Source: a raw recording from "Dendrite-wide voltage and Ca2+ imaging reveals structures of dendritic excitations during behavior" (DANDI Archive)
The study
The authors image voltage and calcium simultaneously across dendritic trees of mouse hippocampal CA2 neurons during behaviour, to ask how electrical excitations and calcium signals are organised across the dendrites.

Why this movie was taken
It is one of many recordings from several mice, collected to sample spontaneous dendritic activity; it was not chosen for a particular event. A male C57BL/6J mouse (101 days) expresses virally delivered Voltron2 (voltage, JF608 dye) and GCaMP8m (brighter when calcium rises). Only GCaMP8m is shown, filmed through an implanted prism with a spinning-disk one-photon microscope. One or a few labelled neurons are in view, with cell bodies where these lie in the field. Top: fluorescence, fixed contrast. Bottom: same field, dF/F against each pixel's 30th percentile in this clip, black -1% to white +85%; slow fading is divided out and dim pixels are damped. Twelve raw frames (41.5 Hz) are averaged per frame, about 0.29 s apart, for 57.52 s, so fast events are blurred. Rigid motion was corrected; leftover motion can outline edges and specks. Clip time starts at 0 s within a longer recording. No usable behaviour or reward times; no scale; orientation may be rotated or mirrored.

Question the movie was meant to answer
Does calcium change in the labelled cell bodies and dendrites during the clip, and if so when, where and how widely?

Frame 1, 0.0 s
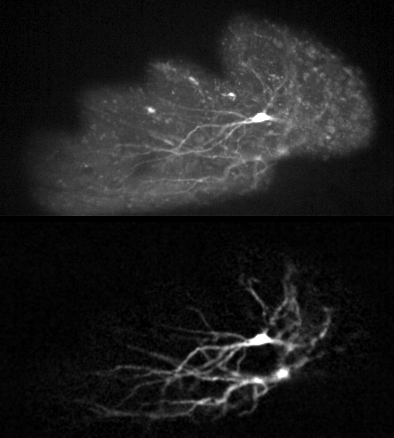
The field holds a few sparsely labelled neurons, presumably CA2 pyramidal cells. One has a bright cell body giving rise to several long, branching dendrites that run together toward one side (probably the apical tree) and shorter processes toward the other (probably basal). A second arbor runs along the edge of the tissue, with two compact bright spots that are probably one or two further cell bodies, dim in raw fluorescence.

In pyramidal neurons generally, synaptic input depolarises dendrites, and somatic spikes propagate back into them. Calcium enters through voltage-gated channels and NMDA receptors, and strong bursts or dendritic spikes add more. GCaMP8m reports that calcium, so the recording asks whether it rises tree-wide or only in individual branches, though 0.29 s averaging hides single spikes and the direction of spread.

The clip opens with calcium already raised in both arbors: dF/F is at or near the display ceiling in the main cell body and the two edge spots, and clear far along thin branches. Such breadth fits recent burst firing with back-propagation better than one local synaptic event. Both arbors being active together suggests shared drive, but coincidence is possible. The onset precedes the clip, so whether calcium is rising or falling is unknown. The separate bright specks in the raw view show no matching change.

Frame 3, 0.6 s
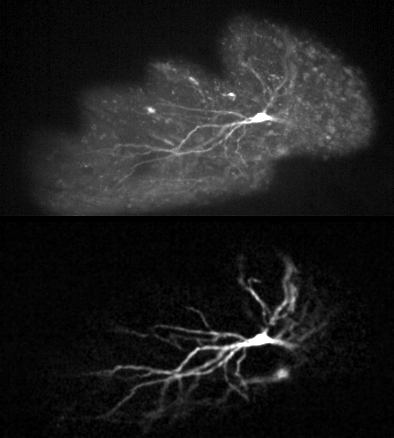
The two arbors now part ways: the GCaMP8m signal grows across the main neuron's dendrites while it drains from the edge arbor. In the main cell, both the long branches and the shorter processes on the other side of the soma brighten in step through 0.3 s to 0.6 s, and the soma stays at the display ceiling. Such a tree-wide gain fits continued bursting with back-propagating spikes, but no branch can be said to lead.

The edge arbor's thick dendrites lose about three-quarters of their signal. One compact spot falls with them, to roughly 25% dF/F, while the other stays near 60%, as expected if that cell stopped firing and cleared its calcium faster from dendrites than from a soma. Its dendrites also fade in raw fluorescence because resting GCaMP8m is dim. The fixed specks beside them stay equally sharp, so a focus shift is unlikely to explain the loss.

The two cells were active together at the opening but stopped at different moments, so any shared drive does not lock their firing burst for burst.

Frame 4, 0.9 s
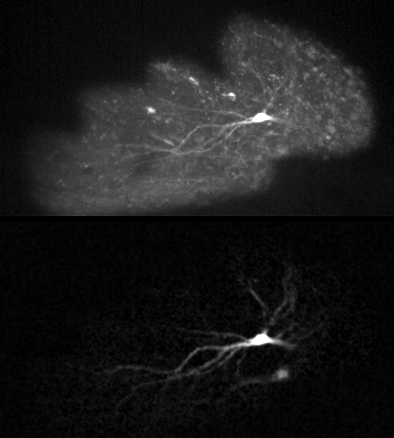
The main neuron has probably stopped its strong firing and is now clearing calcium. GCaMP8m falls across its whole tree within one 0.3 s step: the thin side branches and distal processes on both sides of the soma lose most of their signal, while the thicker trunks near the soma keep a moderate one. Raw fluorescence dims along the same branches, which remain in place and traceable, so calcium decay explains this better than a focus shift.

The thin-first pattern fits known dendritic physiology: fine branches have more membrane per volume, so pumps and exchangers empty them sooner than the soma. Weaker calcium entry far from the soma would look similar. The soma is still at the display ceiling, so any decline there is hidden.

The remaining compact spot dims by about a third and its attached process by about half. This supports a second cell body with its own dendrite, whose soma is losing calcium more slowly than either neuron's dendrites.

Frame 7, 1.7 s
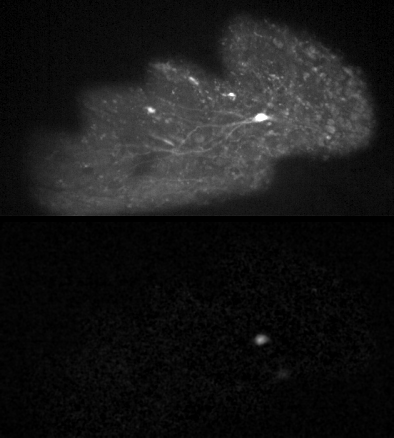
The main neuron has almost finished clearing its calcium transient, and only the soma still holds a clear excess. The dendrites do most of their emptying by 1.2 s. A weak signal then lingers in the proximal trunks with little change through 1.4 s before it, too, vanishes by 1.7 s. That brief stall could mean an extra spike or two added calcium, but it is too small to establish this.

The soma has now dropped below the display ceiling, so its decline is measurable, and it lags the dendrites. This continues the thin-first order, as expected where a large volume is served by relatively little pumping membrane, although a larger starting load would also prolong it. The branches remain visible in raw fluorescence, so they have returned near baseline rather than left focus.

The second cell body follows a similar order: its dendrite disappears by 1.2 s, while its soma fades steadily to a trace. Neither neuron shows a new strong burst.

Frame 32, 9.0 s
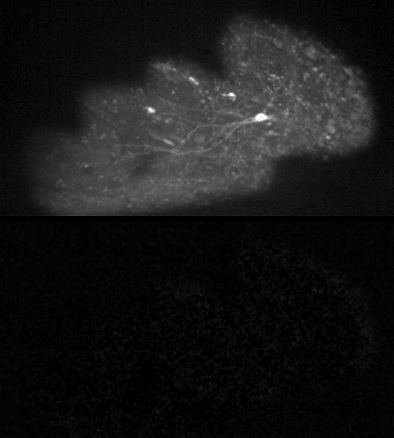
A third neuron has a brief calcium transient while the main neuron stays quiet. The main soma and the second cell body finish clearing by 2.9 s. In the single frame at 4.0 s, GCaMP8m rises modestly along several long branches that converge below the main soma on a small triangular widening, reaching about 13% dF/F there, and continue past it as a process on the far side. A small process nearby brightens too. Neither the main soma nor the edge arbor's soma changes, and the branches follow different paths from both trees, so they belong to another, dimly labelled neuron. The widening is probably its cell body.

Rise along branches on both sides of that point suggests one or a few back-propagating spikes rather than one synaptic site, although a widespread dendritic event cannot be excluded. The specks keep their sharpness, arguing against a focus shift. The signal is almost gone by 4.3 s, as expected of a small load, and no further event follows up to 9.0 s.

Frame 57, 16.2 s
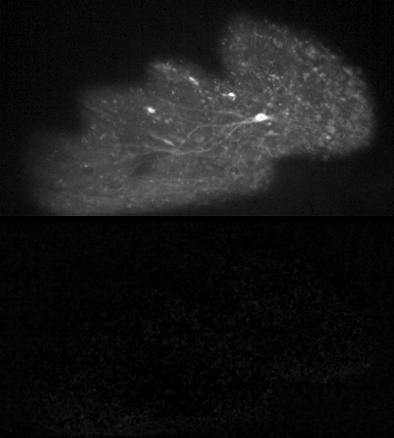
The main neuron stays at resting calcium for most of this interval but has one small transient at 14.2 s. GCaMP8m rises to about 14% dF/F in its soma and faintly along branches on both sides. At 14.4 s the signal holds in the soma and nearest trunks while the finer branches have emptied, and by 15.0 s it is gone. Such a brief, tree-wide rise fits one or a few spikes with back-propagation, far short of the opening burst. The second cell body does not respond.

Just before, at 13.9 s, a short, spindle-shaped structure at the tissue margin, far from the main soma, brightens to about 20% dF/F and is nearly gone by 14.2 s. Nearby specks do not shift or sharpen, so this is a calcium rise in another cell, either in part of a dendrite or in a cell body at the edge of the view. Whether its firing within 0.3 s of the main neuron reflects common input cannot be judged from one pair. The faint rim along the tissue edge near 10.1 s follows no neuron and is probably residual motion.

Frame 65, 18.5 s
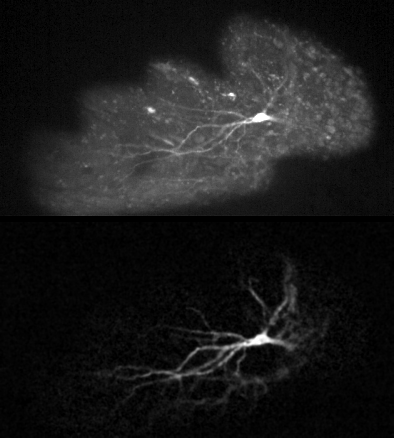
The main neuron fires again, in steps, about 3 s after its small transient. GCaMP8m rises faintly in the soma and proximal trunks at 17.3 s, and by 17.6 s moderately across nearly the whole tree on both sides of the soma, which reaches about 35% dF/F. At 17.9 s the branches ease back while the soma still gains, the same thin-first clearing as before, and at 18.2 s the branches recover slightly, probably through a few more spikes. Calcium then jumps by 18.5 s, taking the soma to about 80%, close to the display ceiling, and brightening distal branches too.

This suggests short groups of spikes followed by a stronger burst adding calcium before the first had cleared. Back-propagation explains the breadth best, although dendritic spikes could contribute and averaging hides where each step began.

The edge arbor joins only in the last step: its winding processes, absent at 18.2 s, appear at 18.5 s together with its two compact spots at roughly 14-20% dF/F. It is therefore probably firing weakly alongside the main neuron. The long branches brighten in continuity with the main soma, supporting their assignment to that cell.

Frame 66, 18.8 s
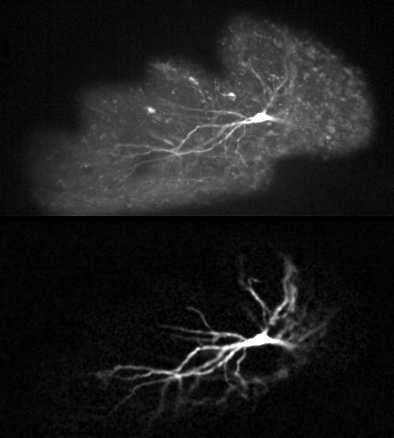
The main neuron loads more calcium through its whole visible tree, so the second, stronger burst is either continuing or began late in the previous averaging window. GCaMP8m pushes the soma and its thick proximal trunks to the display ceiling, and the long branches, their thin side branches and the processes on the other side of the soma all gain together. Fine branches now rise instead of easing back, so fresh entry is outpacing clearance. This tree-wide gain fits repeated back-propagating spikes, perhaps with dendritic spikes, though no branch can be said to lead.

The edge arbor changes much less: its winding dendrites hold while its soma rises modestly, to about 20% dF/F. That difference supports a separate neuron, active at the same time but much more weakly, with just enough calcium entry to balance clearance in its dendrites.

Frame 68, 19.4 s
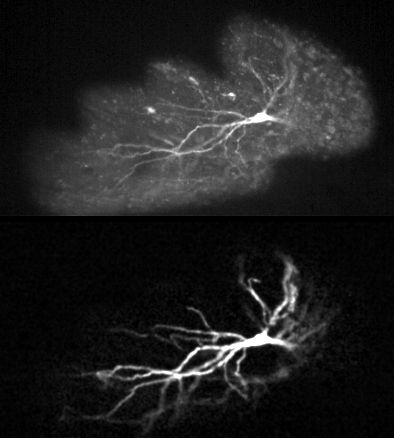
The main neuron takes on still more calcium, most likely from another burst added before the last had cleared. Between 18.8 and 19.1 s its soma and trunks roughly hold while the distal branches gain clearly. By 19.4 s GCaMP8m jumps on both sides of the soma, to the highest level of this episode so far, and fine terminal branches become traceable further out. Fine branches had emptied within a fraction of a second after the opening burst, so this sustained load implies repeated entry, probably by back-propagating spikes, perhaps with dendritic spikes. The soma is at the display ceiling, so its own gain is hidden. Branches look sharper in raw fluorescence simply because their GCaMP8m is brighter, as the fixed specks do not sharpen.

The edge arbor loses nearly half its dendritic signal by 19.1 s, then regains it by 19.4 s, when its soma reaches about 24% dF/F. Its dip while the main tree holds again marks it as a separate cell. Its recovery with the main tree's jump suggests that both neurons fired within the same 0.3 s.

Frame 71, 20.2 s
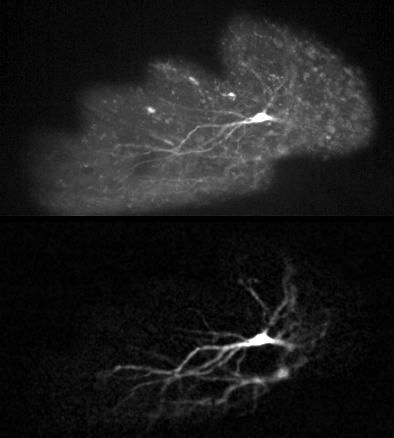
The main neuron has probably stopped its strong bursting and is clearing calcium, while the edge arbor is still gaining. GCaMP8m falls slightly in the main dendrites by 19.7 s, then faster through 20.2 s. Thin side branches and distal processes lose most of their signal, the proximal trunks keep a moderate amount, and the soma stays at the display ceiling, repeating the thin-first clearance.

Against this decline, the edge arbor's winding dendrites strengthen and both its compact spots climb step by step, to about 50% dF/F. Continued spiking in that neuron explains the gain best. Its processes stand out in raw fluorescence only because they are brighter: they keep the same width and the fixed specks around them keep their contrast, so a focus shift does not account for the exchange. The edge cell's load therefore peaks about 0.8 s after the main dendrites begin to empty, which shows overlapping but not locked activity.

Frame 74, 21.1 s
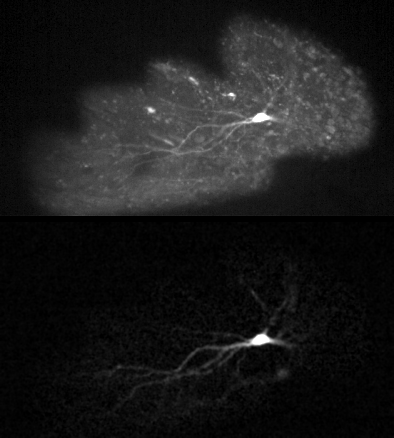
The main neuron adds one more brief burst, then clears calcium again. GCaMP8m falls throughout its tree by 20.5 s, rises at 20.8 s in the long branches, fine side branches and processes beyond the soma, then drops sharply by 21.1 s. My statement at 20.2 s that strong bursting had probably stopped was therefore premature. The rise on both sides of the soma again fits back-propagating spikes. At 21.1 s the fine branches are nearly empty, the proximal trunks keep a moderate signal and the soma stays at the display ceiling, the same thin-first order.

The edge arbor does not share this burst. Its dendrites lose between a third and a half of their signal by 20.5 s and continue down through 20.8 s, when the main tree rises, while its soma fades more slowly. That fits a separate neuron clearing calcium, its soma lagging its dendrites. Unchanged speck sharpness argues that this contrast is physiological.

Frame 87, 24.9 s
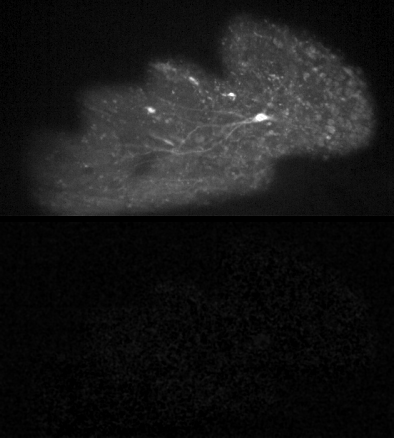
The main neuron stops strong bursting and returns to rest, with its soma clearing calcium far more slowly than its dendrites. GCaMP8m disappears from every visible branch by 21.7 s, including the thick proximal trunks, while the soma has only just dropped below the display ceiling. The soma then fades without interruption, with a time constant near 1 s, to a trace at 24.9 s. This separation favours local clearance by each compartment, with surface-to-volume ratio probably setting the pace. The branches remain traceable in raw fluorescence, so focus loss cannot explain their emptying.

The last signal shrinks to a rounded spot within the cell body. That may include the nucleus, but in cultured hippocampal neurons the nuclear envelope did not measurably slow calcium exchange (PMC1950097), so the thick, poorly pumped centre of the soma is explanation enough. The tail is about twice as slow as after the opening burst, perhaps because repeated bursts left a larger load.

The edge arbor's remaining spot is also gone by 21.7 s. At 23.1 and 24.0 s, very faint segments retrace the branches that rose at 4.0 s, so the third, dim neuron probably has weak transients here while the main cell empties.

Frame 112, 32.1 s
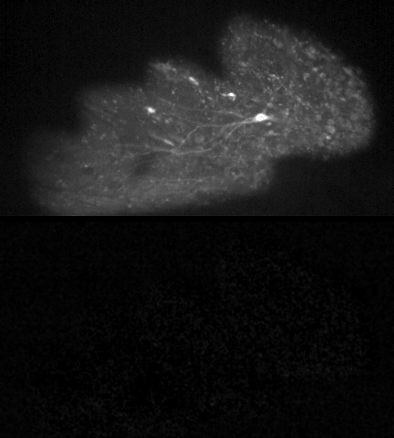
The main neuron finishes clearing its calcium and then rests. The faint somatic trace at 24.9 s is barely detectable at 26.0 s and lost in the noise by 27.2 s, so the soma needed roughly five seconds or more after the last burst to empty, while its dendrites took under one. No soma or branch in either arbor rises above the dF/F noise at the sampled moments through 32.1 s. The main soma and its long branches stay steady in raw fluorescence, so the quiet is not a loss of focus.

Because somatic calcium outlasts a strong burst by more than a second, another one would probably have left a trace; single spikes, brief dendritic events and subthreshold input could still go unseen. This second long silence suggests that the main neuron's strong calcium entry comes in clustered episodes separated by rest, although two episodes are too few to establish a pattern.

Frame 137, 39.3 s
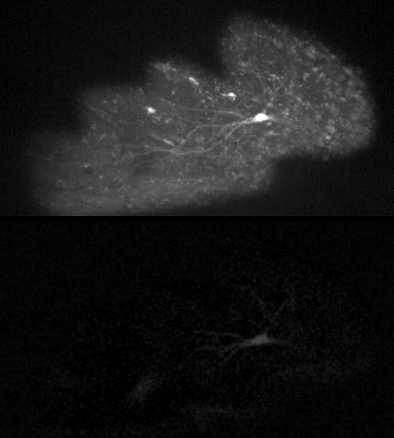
The labelled cells break their rest one at a time. The main neuron has two small transients, far weaker than its bursts. At 33.2 s GCaMP8m rises to about 14% dF/F in its soma and adjoining trunks and is gone by 33.8 s. At 39.0 s a larger rise fills the soma and branches on both sides, including thin processes, and by 39.3 s those branches are already fading while the soma holds near 20%. Each probably reflects one or a few back-propagating spikes.

The largest event belongs to another cell. At 37.6 s the spindle-shaped structure at the tissue margin brightens to about 40% dF/F, with two thin branches running from one end and a process from the other, then is nearly gone by 37.9 s. It is therefore probably a cell body with dendrites, the same structure that lit up at 13.9 s. It rises weakly at 36.1 s, together with the third, dim arbor seen at 4.0 s, which peaks at 36.4 s. It rises again at 38.7 s, one frame before the main neuron's second transient. That order may be chance, since its 37.6 s event is followed by no main-cell rise.

The edge arbor stays quiet. A diffuse patch over a dark oval strengthens slowly from about 35 s; it follows no dendrite, so a changing vessel shadow is likelier than neuronal calcium.

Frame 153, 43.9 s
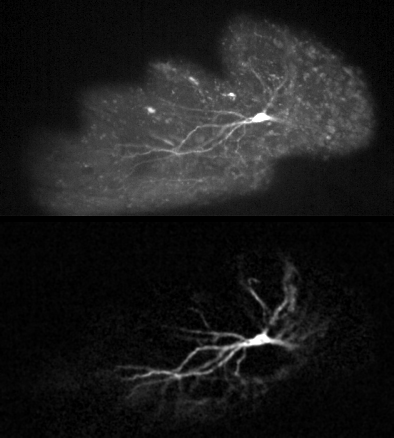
The main neuron returns to strong activity, firing a burst that loads calcium through nearly its whole visible tree. Its small transient clears by 40.2 s, with one weak rise of the marginal cell at 39.6 s, and the main cell then rests through 41.9 s. At 42.2 s GCaMP8m rises to about 30% dF/F in its soma and along branches on both sides, then shrinks to the soma and proximal trunks by 43.1 s, as fine branches again empty first. It climbs again from 43.3 s, and by 43.9 s the soma is close to the display ceiling and the long branches and the processes beyond the soma fill brightly. Back-propagating burst spikes, perhaps with dendritic spikes, fit this breadth.

As at 17.3 s, weaker activity precedes the strong burst, perhaps as excitatory drive builds, but the weak transients at 33.2 and 39.0 s led to no immediate burst.

The edge arbor takes part weakly. Its winding dendrites and compact spots rise to roughly 8-10% at 42.5 s, one frame after the main cell, fade, and return at 43.9 s at about 13-18%. Their path matches the edge arbor's, so they are not branches of the main cell.

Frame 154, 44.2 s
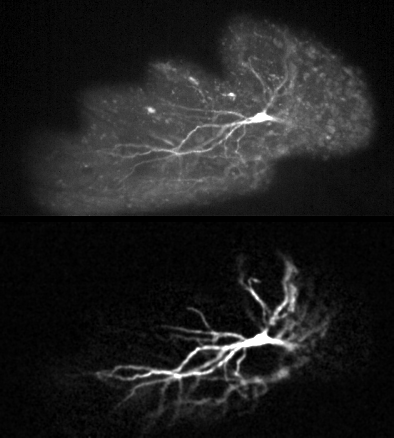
The main neuron's burst continues, or a second one follows within 0.3 s, because calcium entry still outpaces clearance in even its thinnest branches. GCaMP8m now holds the soma and proximal trunks at or near the display ceiling. The long branches, fine side branches and processes beyond the soma all gain together, and several terminal branches can be followed further out. The breadth again fits repeated back-propagating spikes, perhaps with dendritic spikes, though averaging hides any leading branch.

The edge arbor joins in strongly: its winding process becomes continuous and both compact spots more than double, to about 45% dF/F. At 20.2 s that arbor gained as the main tree faded; here both rise within the same 0.3 s while the fixed specks keep their sharpness, so co-activity, perhaps from shared drive, explains this better than a change of focus. The main cell's descending side branches overlap part of the edge arbor, so ownership of some segments stays open.

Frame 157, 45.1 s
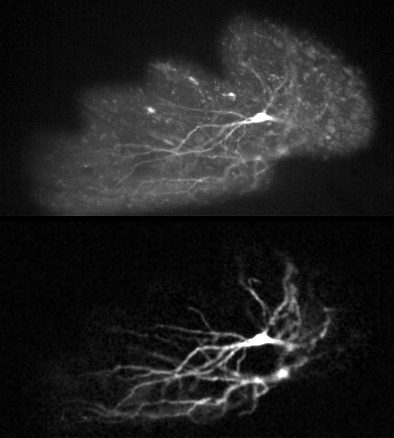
The main neuron's burst is waning while the edge arbor takes over as the more strongly changing cell. GCaMP8m eases through the main tree from 44.5 s and falls further by 45.1 s, yet fine branches keep a moderate signal. Those branches emptied within about 0.3 s after the opening burst, so weaker firing probably still feeds them calcium. The soma stays at the display ceiling.

The edge arbor dips slightly at 44.5 s, then climbs quickly: by 45.1 s its soma is close to the ceiling, its winding dendrites fill far along the tissue edge, and a process beyond the main soma lights up. Such breadth fits back-propagating burst spikes in a separate neuron. The fixed specks keep their contrast and the edge dendrites keep their width as they brighten, so the exchange between the cells is one of calcium rather than focus. As at 20.2 s, the edge cell's load is still growing about 0.9 s after the main tree's has begun to fall. The two neurons share the episode but not the timing of their bursts.

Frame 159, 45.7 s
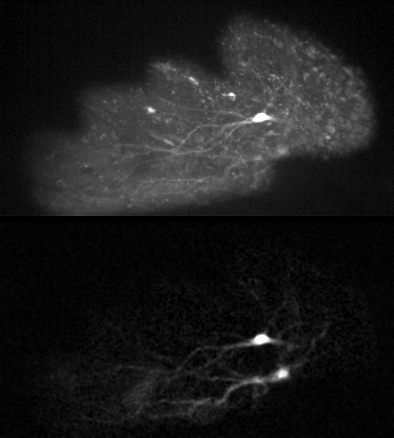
Both neurons have probably stopped their strong firing and are clearing calcium, the main cell first. By 45.4 s GCaMP8m has dropped sharply in the main tree's fine branches and trunks, while the edge arbor's dendrites largely hold. By 45.7 s the edge dendrites lose about half their signal too, and the main trunks keep only a weak one. The main soma stays at the display ceiling, repeating the thin-first order. The offset probably means that the edge neuron fired slightly longer, since its dendrites fall just as abruptly once they start, though slower emptying of its thicker branches could contribute.

The edge arbor now separates into compartments: one compact spot stays bright with a moderately filled dendrite leading from it, whereas the other falls nearly in step with the dendrites. The first therefore behaves like a soma and the second more like a branch point, so my earlier suggestion of possibly two cell bodies there looks less likely.

The diffuse patch among the distal dendrites has strengthened through the episode, which fits a vascular response or scattered light better than calcium in any one branch.

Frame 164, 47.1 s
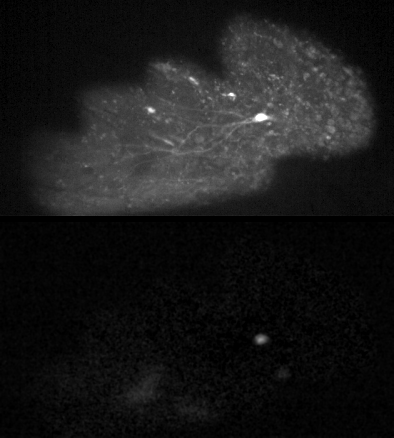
The main neuron fires once more, then stops and clears its calcium, so my 45.7 s statement that both cells had probably finished was premature. By 46.0 s GCaMP8m refills the long branches, the processes beyond the soma and many fine side branches. By 46.2 s it extends further along the distal long branches while some finer ones ease slightly, so calcium entry probably continued through back-propagating burst spikes, perhaps with dendritic spikes.

Clearance follows the familiar order: only the proximal trunks keep a weak signal at 46.5 s, and by 47.1 s only a rounded somatic spot remains, again possibly including the nucleus.

The edge arbor does not share this burst. Its dendrites have nearly emptied by 46.0 s, while its compact spot fades steadily to a trace, supporting a soma. Its branches leave raw fluorescence because their calcium is gone; the specks among them stay sharp. The diffuse patch stays almost level through the burst and after the dendrites empty, so it does not follow neuronal calcium.

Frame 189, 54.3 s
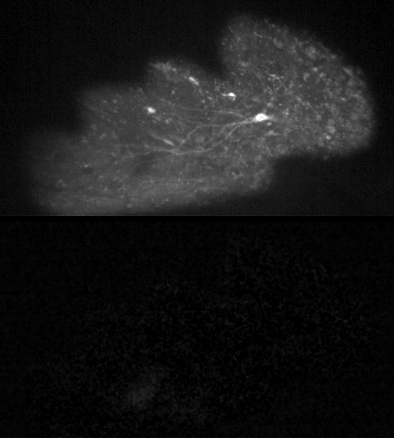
The main neuron finishes emptying its soma and then rests, and the edge neuron does the same. The rounded somatic GCaMP8m signal and the edge arbor's faint compact spot are both lost in the noise by 48.6 s, and neither cell rises again through 54.3 s. Brief or weak events could still be missed.

The third, dim neuron is active meanwhile. In the single frame at 48.8 s, GCaMP8m rises to about 10% dF/F along the same converging branches, triangular widening and small nearby process that lit up at 4.0 s, and is almost gone by 49.1 s. The repeat confirms one cell with its own tree, probably firing one or a few spikes, and it again does so while the main soma is silent.

The main soma cleared within about two and a half seconds of its last burst, against roughly five after the 17-21 s episode. Both episodes contained repeated bursts, so repetition alone does not set the tail. The earlier, longer episode probably left a larger load, but the display ceiling hides the peaks needed to test that.

The diffuse patch outlasts all the bursts and fades only slowly, further favouring a vascular or tissue change over neuronal calcium.

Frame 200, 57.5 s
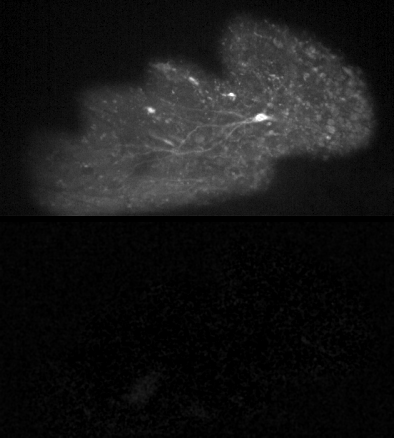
The main neuron stays at resting calcium to the end of the clip: neither its soma nor its branches rise above the dF/F noise, while raw fluorescence keeps both visible. Its final rest has thus lasted about nine seconds, though single spikes could be missed.

At 56.4 s a very faint GCaMP8m pattern, about 4% dF/F, retraces the branches below the main soma that rose at 4.0 and 48.8 s, and is gone in the next frame. It matches that third, dim neuron and not the edge arbor, so a weak calcium transient there is likely. The diffuse patch persists, as a tissue or vascular change would.

Over the clip, the main neuron's strong calcium entry was tree-wide and clustered near 0, 17-21 and 42-46 s, with small isolated transients at 14.2, 33.2 and 39.0 s. Its dendrites emptied before its soma. The edge arbor was active only during those three episodes, but rose and fell on its own schedule within each, so the cells may share drive without firing burst for burst. The marginal and dim neurons had brief transients of their own between the episodes.

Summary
A sparsely labelled neuron, presumably a CA2 pyramidal cell, spends most of the clip at resting calcium. Strong, tree-wide calcium entry interrupts this near 0–1, 17–21 and 42–46 s. In pyramidal cells generally, bursts propagate back into dendrites and open voltage-gated calcium channels. That probably explains why GCaMP8m rises together in the soma, long branches and processes beyond the soma, as at 44.2 s. Dendritic spikes, which CA2 dendrites can fire in slices (PMC4270080), may contribute. Within the later two episodes, calcium rises repeatedly before it has cleared. Small isolated transients occur at 14.2, 33.2 and 39.0 s.

Clearance follows a consistent order: fine branches, proximal trunks, then soma. At 21.1 s the trunks are fading while the soma remains at the display ceiling, and the soma empties over roughly two to five seconds. A second neuron along the tissue edge is active during all three strong episodes and at no other time, but on its own schedule. Two further cells, a dim arbor below the main soma and a spindle-shaped cell at the tissue margin, have brief transients between the episodes.

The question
Yes: calcium changes clearly in the main neuron's soma and dendrites. Strong rises near 0–1, 17–21 and 42–46 s reach most of its visible tree (0.6, 19.4 and 44.2 s), against rest at 9.0, 32.1 and 57.5 s. The small transients reach about 14–20% dF/F in the soma; at 14.2 and 39.0 s they include branches on both sides. The edge arbor fills at 0.0, 20.2 and 45.1 s. Fixed specks keep their sharpness throughout, so these are calcium changes rather than focus shifts. The marginal cell rises at 13.9, 37.6 (the largest), 38.7 and 39.6 s. The dim arbor rises at 4.0, 36.4 and 48.8 s, and very faintly near 24 and 56.4 s. The movie therefore answers when, where and how widely for several cells. Averaging hides where each event began, and the display ceiling hides peak sizes.

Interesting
1. Somatic calcium outlasts dendritic calcium, ending as a rounded spot. Surface-to-volume differences could explain this. A slow nucleus is less likely, since the nuclear envelope did not measurably slow calcium exchange in cultured hippocampal neurons (PMC1950097). The order is firm; the mechanism is not, because out-of-focus background may make thin branches seem to empty sooner. Fit decays in unsaturated, background-corrected raw data, and compare nucleus-excluded with nucleus-targeted GCaMP.

2. Weaker rises precede strong bursts at 17.3 and 42.2 s, yet those at 14.2, 33.2 and 39.0 s lead to none within about 3 s. Building excitatory drive could sometimes cross a burst threshold. Confidence is low, with two examples. Use the Voltron2 channel to count spikes and measure subthreshold depolarisation before many bursts.

3. The edge neuron is active only during the main neuron's strong episodes, but not with every burst: at 20.8 and 46.0 s the main cell rises while it fades. In the two later episodes its load peaks nearly a second after the main cell's, whereas at the opening it fades first. Shared drive acting on independently bursting cells is possible. Confidence is moderate for the overlap and low for the cause, with three episodes. Test it in longer recordings by comparing both neurons' voltages.

